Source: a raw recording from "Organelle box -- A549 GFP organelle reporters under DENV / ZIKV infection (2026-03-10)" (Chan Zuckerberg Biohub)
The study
Live human lung adenocarcinoma cells (A549), each well carrying one GFP-tagged organelle marker, were imaged in 3D every 6 h on a spinning-disk confocal in two uninfected wells, a Dengue-virus well and a Zika-virus well. The collection allows one marker to be compared across these conditions.

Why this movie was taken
It is one of 16 fields filmed with this marker in the Dengue well (C5); nobody chose it for what it shows. Left panel: GFP-tagged G3BP1, a marker for stress granules, as a maximum projection that may not span the cells' whole depth (gamma 0.7, fixed contrast, brightest parts can saturate). Right panel: label-free phase of the same field, one plane, reconstructed from brightfield. Four frames, at 0, 6, 12 and 18 h after the first; filming began a few hours after virus was added, dose not given. 0.353 µm per pixel. No channel reports which cells are infected. Cells can move, divide or detach unseen between frames; bleaching, drift and focus are uncorrected. Fields of one well may overlap and are not independent replicates.

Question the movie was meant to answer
Does the distribution or brightness of G3BP1, or the cells' shape and number, change over 18 h in a Dengue-infected well, in which cells, and does this differ from uninfected wells?

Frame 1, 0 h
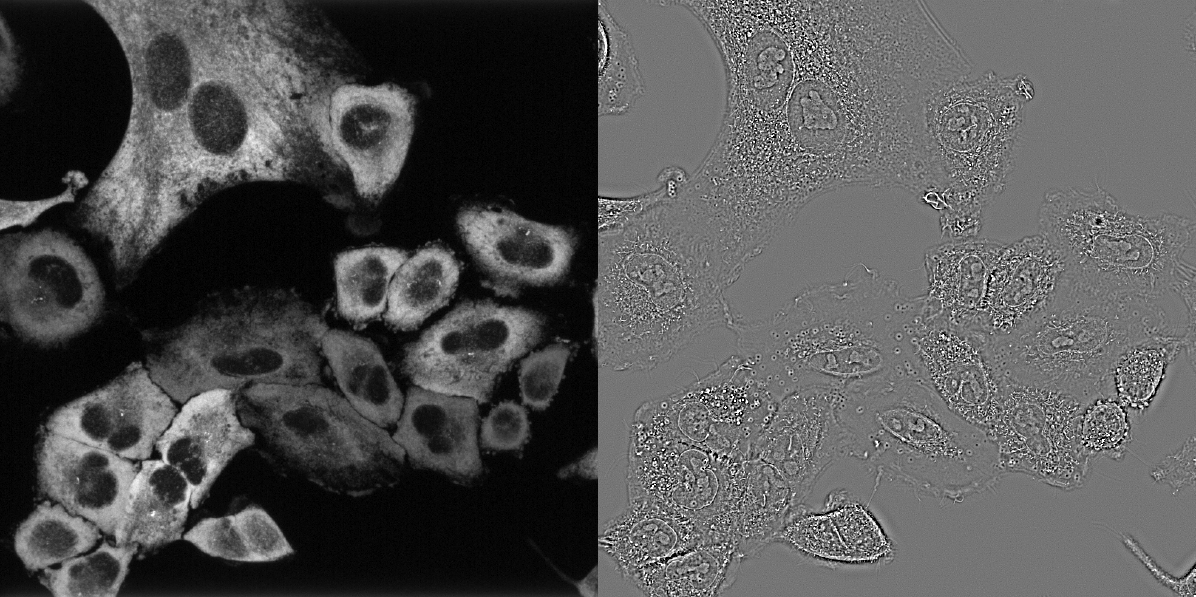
These A549 lung carcinoma cells carry GFP-tagged G3BP1, an RNA-binding protein that is normally dispersed through the cytoplasm. In other work, when stress stalls translation initiation, untranslated mRNA leaves polysomes and G3BP1 condenses with it into stress granules, seen as discrete bright foci. Dengue replicates its RNA in the cytoplasm on ER membranes; double-stranded RNA sensing through PKR could trigger granules, but dengue and Zika suppress them in other work (PMC5225315), so even infected cells might stay diffuse.

At this first time point the cells look largely unstressed by this measure: G3BP1 fills the cytoplasm and is mostly excluded from nuclei, with no field-wide granules. A few cells hold small bright specks, several near or over the nucleus. Cells in uninfected wells carry similar lone specks, so these are probably a baseline feature of the reporter line rather than a response to virus. G3BP1 level differs between neighbours, probably through unequal expression or cell thickness.

Most cells are spread and adherent, many in a loose island with open substrate around it. A giant cell with two nuclei stretches between concave free edges, probably a product of failed cytokinesis, common in cancer lines, rather than of infection. Two compact, rounded cells at the island's margin still exclude G3BP1 from a nucleus, so they are not in mid-mitosis; they could be newly divided, poorly attached or unwell. A thick, joined pair below them, split by a straight boundary, is probably two recent daughters. Nothing here identifies infected cells.

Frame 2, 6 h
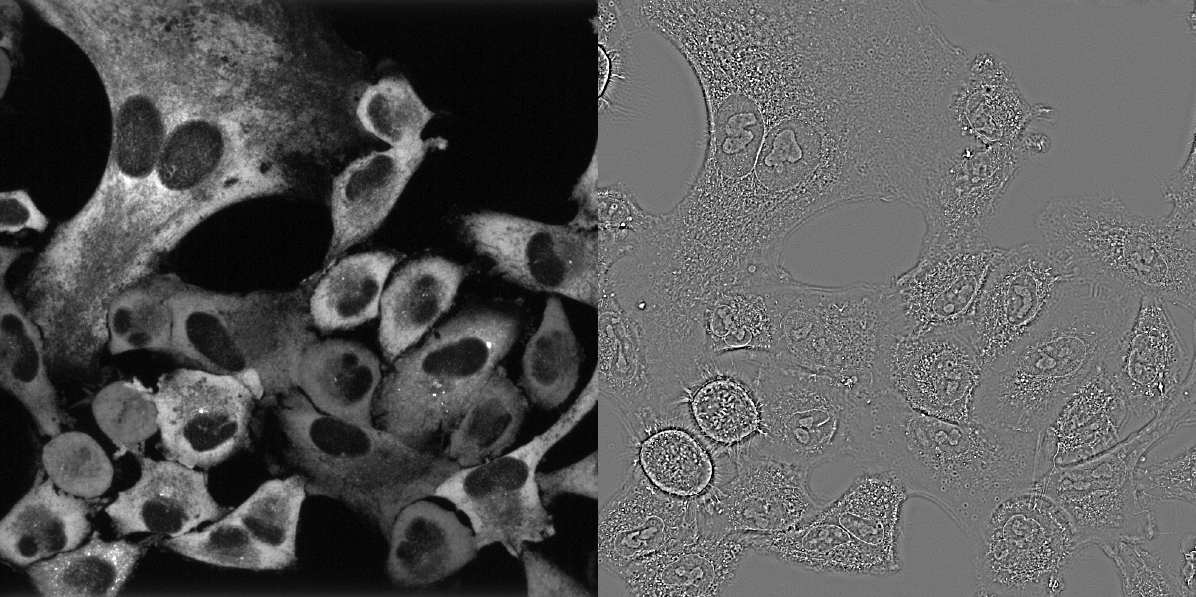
The culture is still growing and moving, with no clear sign of virus-induced damage. Two neighbouring cells in the island have rounded up, held by radiating retraction fibres, and G3BP1 now fills each without a nuclear shadow. This fits mitosis, when the nuclear envelope breaks down and cytoplasmic protein mixes throughout the cell. Where one cell sat beside the giant cell, two joined cells now lie, probably daughters, though a neighbour could have crawled in unseen. The two compact cells at the margin appear to have been replaced by flatter ones, which suggests they spread and makes "unwell" less likely. The giant cell keeps both nuclei and has met the island, enclosing a pocket of bare substrate.

G3BP1 remains mostly diffuse, but a few cells now hold clearer clusters of bright foci in the cytoplasm. These could be early stress granules or GFP aggregates. Most neighbours lack them, so any stress response is confined to individual cells, and infection cannot be assigned as its cause.

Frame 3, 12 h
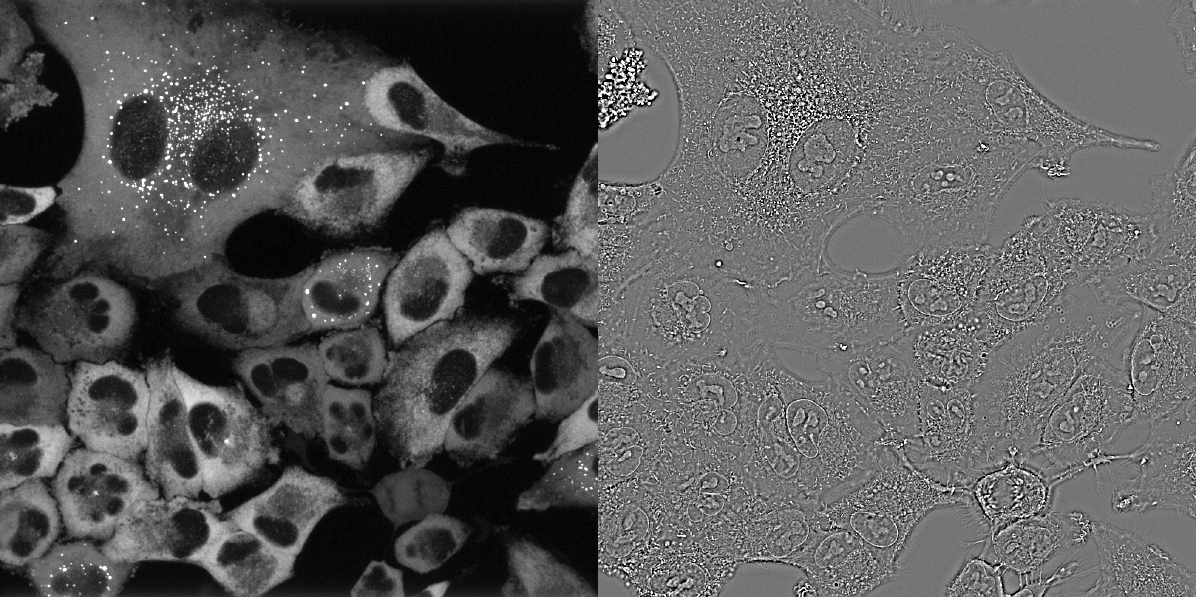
The giant binucleate cell has moved its G3BP1 into condensates: its cytoplasm was free of bright foci at 6 h and now holds roughly 250, mostly small, round and about 1 µm or less across, densest around and between the nuclei. The diffuse pool between them has lost its fibrous, uneven texture. This fits stress granule assembly on mRNA released from stalled translation. It fits at least as well the small, round G3BP1 bodies that A549 cells form when double-stranded RNA activates the nuclease RNase L; those need neither PKR nor eIF2α phosphorylation (PMC7008361). Dengue often activates RNase L in infected A549 cells, but not in all of them (PMC8177694). A few other cells, including one in the island, one at its lower edge and one at the right border, carry similar foci, while most neighbours stay diffuse, so the trigger acts cell by cell. Viral RNA sensing is plausible, but unproven here without an infection marker.

Many island cells have lobed or indented nuclei, some cupping a pale, round G3BP1-containing zone. Lobed nuclei were already present at 0 h and are common in uninfected wells, so lobing is probably a trait of this line, perhaps from mitotic errors, and not a sign of infection.

The two rounded cells have been replaced by flat ones, consistent with completed division. Another cell is in anaphase: G3BP1 fills it except for two parallel bands where the separating chromosomes lie. A shrivelled, granular cell at the upper left edge appears to be dying.

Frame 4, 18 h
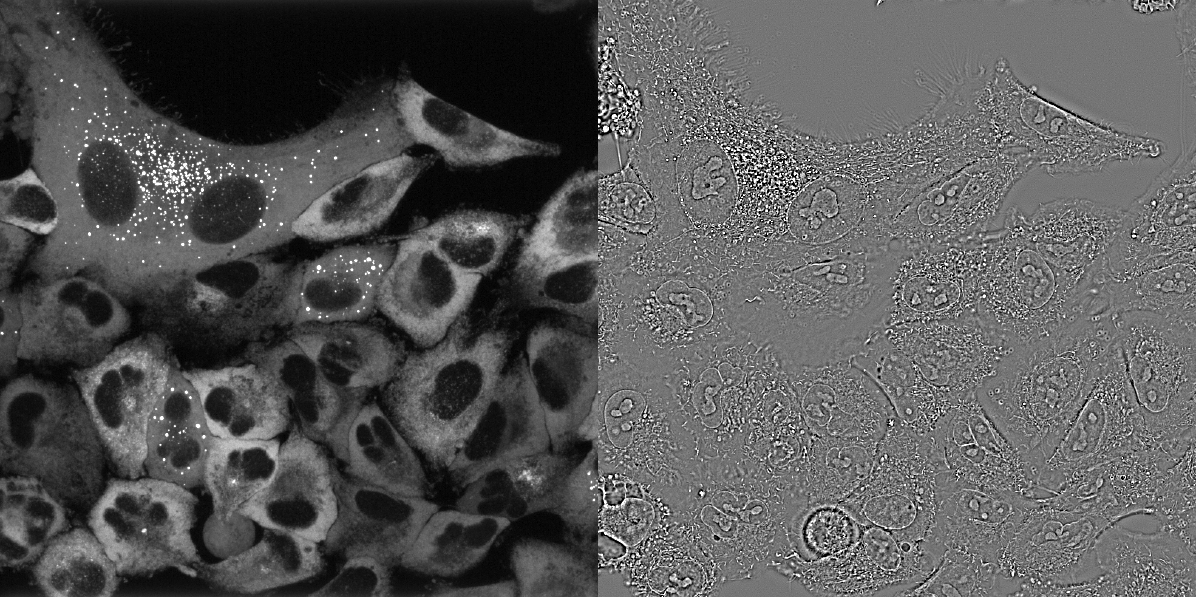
The giant binucleate cell keeps its G3BP1 condensates, still more than 200, while pulling back its outer margin. A concave edge trailing fine retraction fibres now borders substrate it covered at 12 h, and its foci crowd between nuclei that have moved apart, from roughly 30 to 40 µm between centres. A smooth diffuse pool remains, so condensation is partial. Stress granules usually dissolve once translation recovers, so foci at both time points suggest sustained or recurring stress, RNase L-dependent bodies, or stable aggregates. Retraction could reflect tension or migration as easily as infection.

The condensates remain confined to a minority. One island cell still holds them, a cell at the right border also has them, and another island cell now shows scattered foci in a smooth cytoplasm where none were obvious before, though cells have shifted there.

Lobed nuclei persist. Beside one, the pale round zone has given way to a bright, mesh-like G3BP1 patch, and a few other cells hold similar patches, some grainy with foci. Such patches also appear in other fields of this Dengue well and were not seen in the uninfected fields compared, so they are a better candidate for a virus-linked change than the nuclear shape. They could be perinuclear, ER-rich replication areas, where dengue gathers its replication sites in other work (PMC10754076), with G3BP1 held there by viral RNA, since a dengue non-coding RNA binds it (PMC4081823); that is a guess.

A newly rounded cell, evenly filled with G3BP1, is probably in mitosis. The island has filled in and the bare pocket has nearly closed, so there is no widespread cell loss.

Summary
G3BP1 is normally dispersed through the cytoplasm. When translation initiation stalls, it can condense with released mRNA into stress granules. At 0 h these cells held mostly diffuse, nucleus-excluded G3BP1 with a few specks. By 6 h a few cells had small clusters of foci, while two rounded neighbours, probably in mitosis, had even G3BP1 throughout. Between 6 and 12 h the giant binucleate cell formed roughly 250 small round foci, densest around and between its nuclei, and a few other cells carried similar ones. At 18 h the giant cell still had more than 200 while its free margin retracted. One island cell and one at the right border also still had them, and another island cell showed foci where none had been obvious. Most cells stayed diffuse. A few cells had mesh-like G3BP1 patches beside the nucleus at 18 h. Meanwhile the island filled in, with an anaphase cell at 12 h and another rounded cell at 18 h, despite one apparently dying cell.

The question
Partly answered. G3BP1 distribution changed strongly in a minority of cells: the 6 and 12 h frames bracket the switch in the giant cell, and 18 h shows its foci had not gone. By one detector, bright foci across the field went from 56 and 99 at 0 and 6 h to 320 and 290 at 12 and 18 h. Three fields from the two uninfected wells stayed at 40 to 95 throughout, mostly lone specks, and showed neither foci-filled cells nor mesh-like patches. Two other fields of this Dengue well showed both, so the change belongs to the Dengue well, not only to this field. With one infected well and no infection marker, it still cannot be assigned to infected cells. Typical G3BP1 brightness within cells fell by nearly a fifth, against about 3 to 12% in uninfected fields; crowding, cell turnover and uncorrected bleaching make that small difference uncertain, and the brightest foci are clipped. Cell shape changed through spreading, rounding and retraction. The area covered by cells rose from about 45 to 65%, and it rose in uninfected fields too, so no widespread loss is seen. Lobed nuclei are common in uninfected wells and do not mark infection.

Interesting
First, as foci appeared in the giant cell, its fibrous, uneven G3BP1 became smooth, with fine texture falling about threefold. G3BP1 may have left polysome- or ER-associated mRNA to join stress granules, or RNase L may have destroyed that mRNA and produced its own small round G3BP1 bodies, as double-stranded RNA does in A549 cells (PMC7008361). I am confident of the change, but unsure of the cause. RNase L and PKR knockouts, poly(A) RNA FISH and emetine would separate them: in that work emetine blocks double-stranded-RNA-induced stress granules but leaves RNase L-dependent bodies unaffected.

Second, mesh-like patches lie beside a few nuclei at 18 h, and recur in the Dengue well but not in the uninfected fields compared. These could be viral replication areas that hold G3BP1. Confidence in that identity is low, because nothing here labels virus or ER. Staining for double-stranded RNA, NS3 and an ER marker, with mock controls, would decide.

Third, foci appear in isolated cells among diffuse neighbours. Unequal infection could do this, as could uneven PKR or RNase L activation; in other work only some dengue-infected A549 cells activate RNase L (PMC8177694). G3BP1 expression could also set the threshold. The patchiness is clear, its cause unknown. Frequent imaging with an infection reporter, then single-cell staining for phospho-eIF2α and for a host mRNA that RNase L destroys, would separate these.

